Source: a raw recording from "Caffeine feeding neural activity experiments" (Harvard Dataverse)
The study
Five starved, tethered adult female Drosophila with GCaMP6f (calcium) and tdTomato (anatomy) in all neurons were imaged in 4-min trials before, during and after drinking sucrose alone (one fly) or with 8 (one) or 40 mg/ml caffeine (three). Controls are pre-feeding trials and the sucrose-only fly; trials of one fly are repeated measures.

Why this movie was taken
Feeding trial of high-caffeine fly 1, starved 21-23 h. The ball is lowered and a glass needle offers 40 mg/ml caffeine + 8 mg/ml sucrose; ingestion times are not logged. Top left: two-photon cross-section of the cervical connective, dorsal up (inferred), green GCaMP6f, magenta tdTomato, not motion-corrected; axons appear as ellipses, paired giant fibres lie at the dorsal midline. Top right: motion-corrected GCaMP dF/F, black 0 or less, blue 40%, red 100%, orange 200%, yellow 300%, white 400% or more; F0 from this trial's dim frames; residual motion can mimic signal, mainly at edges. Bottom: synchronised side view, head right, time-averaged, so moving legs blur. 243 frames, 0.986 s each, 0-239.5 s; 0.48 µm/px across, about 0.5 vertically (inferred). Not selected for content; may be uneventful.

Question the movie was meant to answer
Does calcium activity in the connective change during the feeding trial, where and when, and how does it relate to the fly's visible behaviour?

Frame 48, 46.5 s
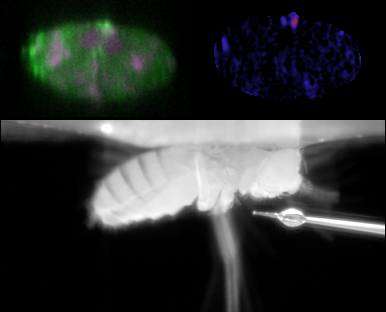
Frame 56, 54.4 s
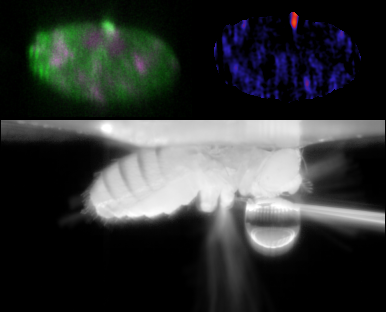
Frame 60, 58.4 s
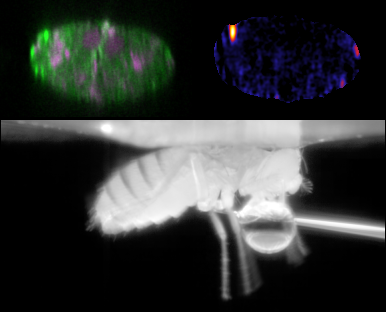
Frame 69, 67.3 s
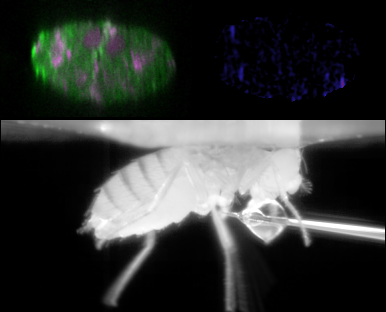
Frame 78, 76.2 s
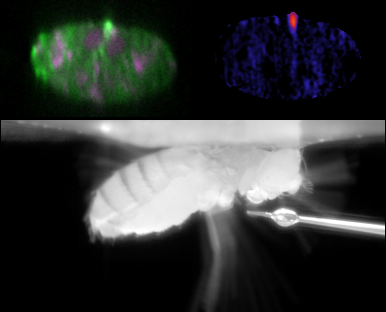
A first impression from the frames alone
A one-sided dorsolateral axon fires strongly once, as the fly settles onto its first drop. The spot appears at 57.4 s as leg sweeping eases, exceeds 300% by 58.4 s, stays near 300-330% through 63.3 s and is almost silent at 67.3 s. Its raw GCaMP rises several-fold. It fades while the drop is still shrinking and before the legs move, and neither the drinking at 104-118 s nor the second large meal brings it back. It therefore follows neither swallowing, contact nor stillness. It precedes the flanking-pair flare at 60-62 s by about 3 s, so feeding onset may recruit pathways in sequence. Inference: a first-contact or commitment signal, an adapting taste or touch signal, or a postural signal from the downward tilt of the abdomen.

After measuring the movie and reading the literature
One nerve fibre flares once at first drop
In one hungry fly, one spot near the upper side of its neck nerve lit up strongly once, for about eight seconds, as the fly stopped sweeping its legs and settled onto its first big drop; what caused it cannot be told from a single event, and spots at similar positions in three of four other flies, one of them not being fed, lit up repeatedly.

The cause of this flare is untested: it happened once, in one fly, and repeated first-drop trials, posture or touch controls and cell identity are not available. What is seen is solid. As the starved fly stopped sweeping its legs and settled onto its first large drop, one small patch near the upper side of the neck connective brightened to about 320% above baseline, held for six frames and faded over four more. It went from 0.30 at frame 58 to 3.05-3.35 at frames 60-65 and never exceeded 0.33 outside the event. Raw green rose more than fourfold. tdTomato also rose slightly, in about the proportion seen at another bright spot. The patch lies 5.6 µm from the lateral-edge spot and both are visible at once. One-second averaging of a single section cannot create it, but blur could merge neighbouring axons.

The mirror site stays quiet, yet a right-edge spot and the dorsal flanking pair rise within the same few seconds. They also fired together at 5-7 s and 43-44 s, before any large drop, so the reported order is not specific to feeding. The drop had been against the head for about three seconds before the patch lit. Leg stopping, the fastest abdominal lowering and a foreleg in or behind the drop coincide with it. None is sufficient on this evidence: the abdomen stays low and later movement and stillness leave the patch silent, and it is still bright for two frames after the foreleg is out.

In 3 of 4 other flies, spots at roughly similar positions flare repeatedly: in the unfed sucrose fly as it walks or moves its forelegs, in low-caffeine fly 1 during leg sweeping, and in high-caffeine fly 3 as it goes still after its first large drop but also at other times and on both sides. The fourth has no clear match, and cell identity across flies is unknown. 0 of 3 other feeding trials show a one-time, one-sided flare. The same fly at 32 min shows nothing above 0.78 there.

The source paper says activity during feeding followed walking; its new result is late caffeine waves. Connective axons carrying movement, rest, foreleg action and proboscis extension are known, as are ascending leg sweet-taste neurons that promote feeding initiation. What is left as new is a description of one event. I favour a movement-, posture- or body-contact-related axon (about 50%). An adapting taste or touch signal (about 25%) and a feeding-commitment signal (about 12%) are not excluded.

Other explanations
1. Adapting taste or touch signal from a leg or mouthparts wetted by the first drop, about 25%. For: first wetting, foreleg in the drop at frames 59-63, one-sidedness, single occurrence. Against: drop reaches the head about 3 s earlier; renewed foreleg/drop contact at about 129-143 s (by eye) gives nothing, though adaptation could explain that. Not testable here. 
2. Feeding-initiation or commitment signal, about 12%. For: timing; high-caffeine fly 3 flares at a similar place and moment. Against: silent at later feeding in the same trial; similar-position spots active in an unfed fly; 1 event. 
3. Proboscis-extension ascending neuron, about 5%. Against: published PE-ANs ramp over PE trains and should recur; extensions were not scored here. 
4. Motion, focus or registration artefact, about 5%. For: tdTomato rises slightly in parallel. Against: several-fold rise in raw green, stable anatomy, separate site. 
5. Caffeine pharmacology, about 3%. Against: begins before appreciable drinking; one spot only; the paper's waves came after 29 min.

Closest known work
Nearest: PMC9411199 (opened): same preparation and dataset; activity during feeding said to track walking. Left as new: only the description of one single-axon flare at first settling, n = 1, cause unknown. 
PMC10076225 (opened, passages): ascending neurons in the same connective encode walking, rest, foreleg movement, eye grooming, proboscis extension. Same: behaviour-locked single axons. Differs: identified lines, no drop feeding in the passages read, no one-time flare. 
PMC9605690 (opened, passages): about 100 descending axons per fly; walking axons spread through the dorsal connective; some odour-encoding. Differs: no feeding in the passages read. 
PMC4762887 (opened, passages): ascending tarsal sweet neurons run through the connective and are needed for feeding initiation; thoracic ones suppress locomotion. A candidate pathway; no recording of a connective axon during a meal in the passages read. 
PMC11446846 (opened, passages): feeding-linked halting uses brain walk-OFF neurons; ascending Brake neurons act in grooming. Mechanism, not this event. 
PMC6197219 (opened, passages): moonwalker ascending and descending neurons in the connective; no feeding in the passages read.

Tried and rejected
Motion shifting the neighbouring lateral spot into view: rejected, both spots visible together in raw green and shifts too small. tdTomato rise as proof of artefact: rejected, similar red/green proportion at another bright spot, but bleed-through itself was not measured. Averaging and display: each frame is a mean of 16 scans from one optical section, with no depth projection; averaging blurs onset to about 1 s and cannot create a flare across about 10 frames. A low F0 could inflate dF/F, but raw green rises more than fourfold. The optical blur can merge neighbouring axons, so 'one axon' is not proven. Abdominal lowering as sole cause: the next fastest lowering gave no response but was half as fast, so a velocity threshold is not excluded. Abdomen position: correlation -0.06. Mirror partner: none above 0.57. Needle tip touching a mid leg: the tip stays close through frame 72 after the spot is gone, not supported. Same-fly recurrence at 32 min: none above 0.78. The detector finds the known bright spots in the main movie, so its negatives count. Not run: this fly's unfed trial and the sucrose-only feeding trial (not among the movies offered), scoring of proboscis extensions.

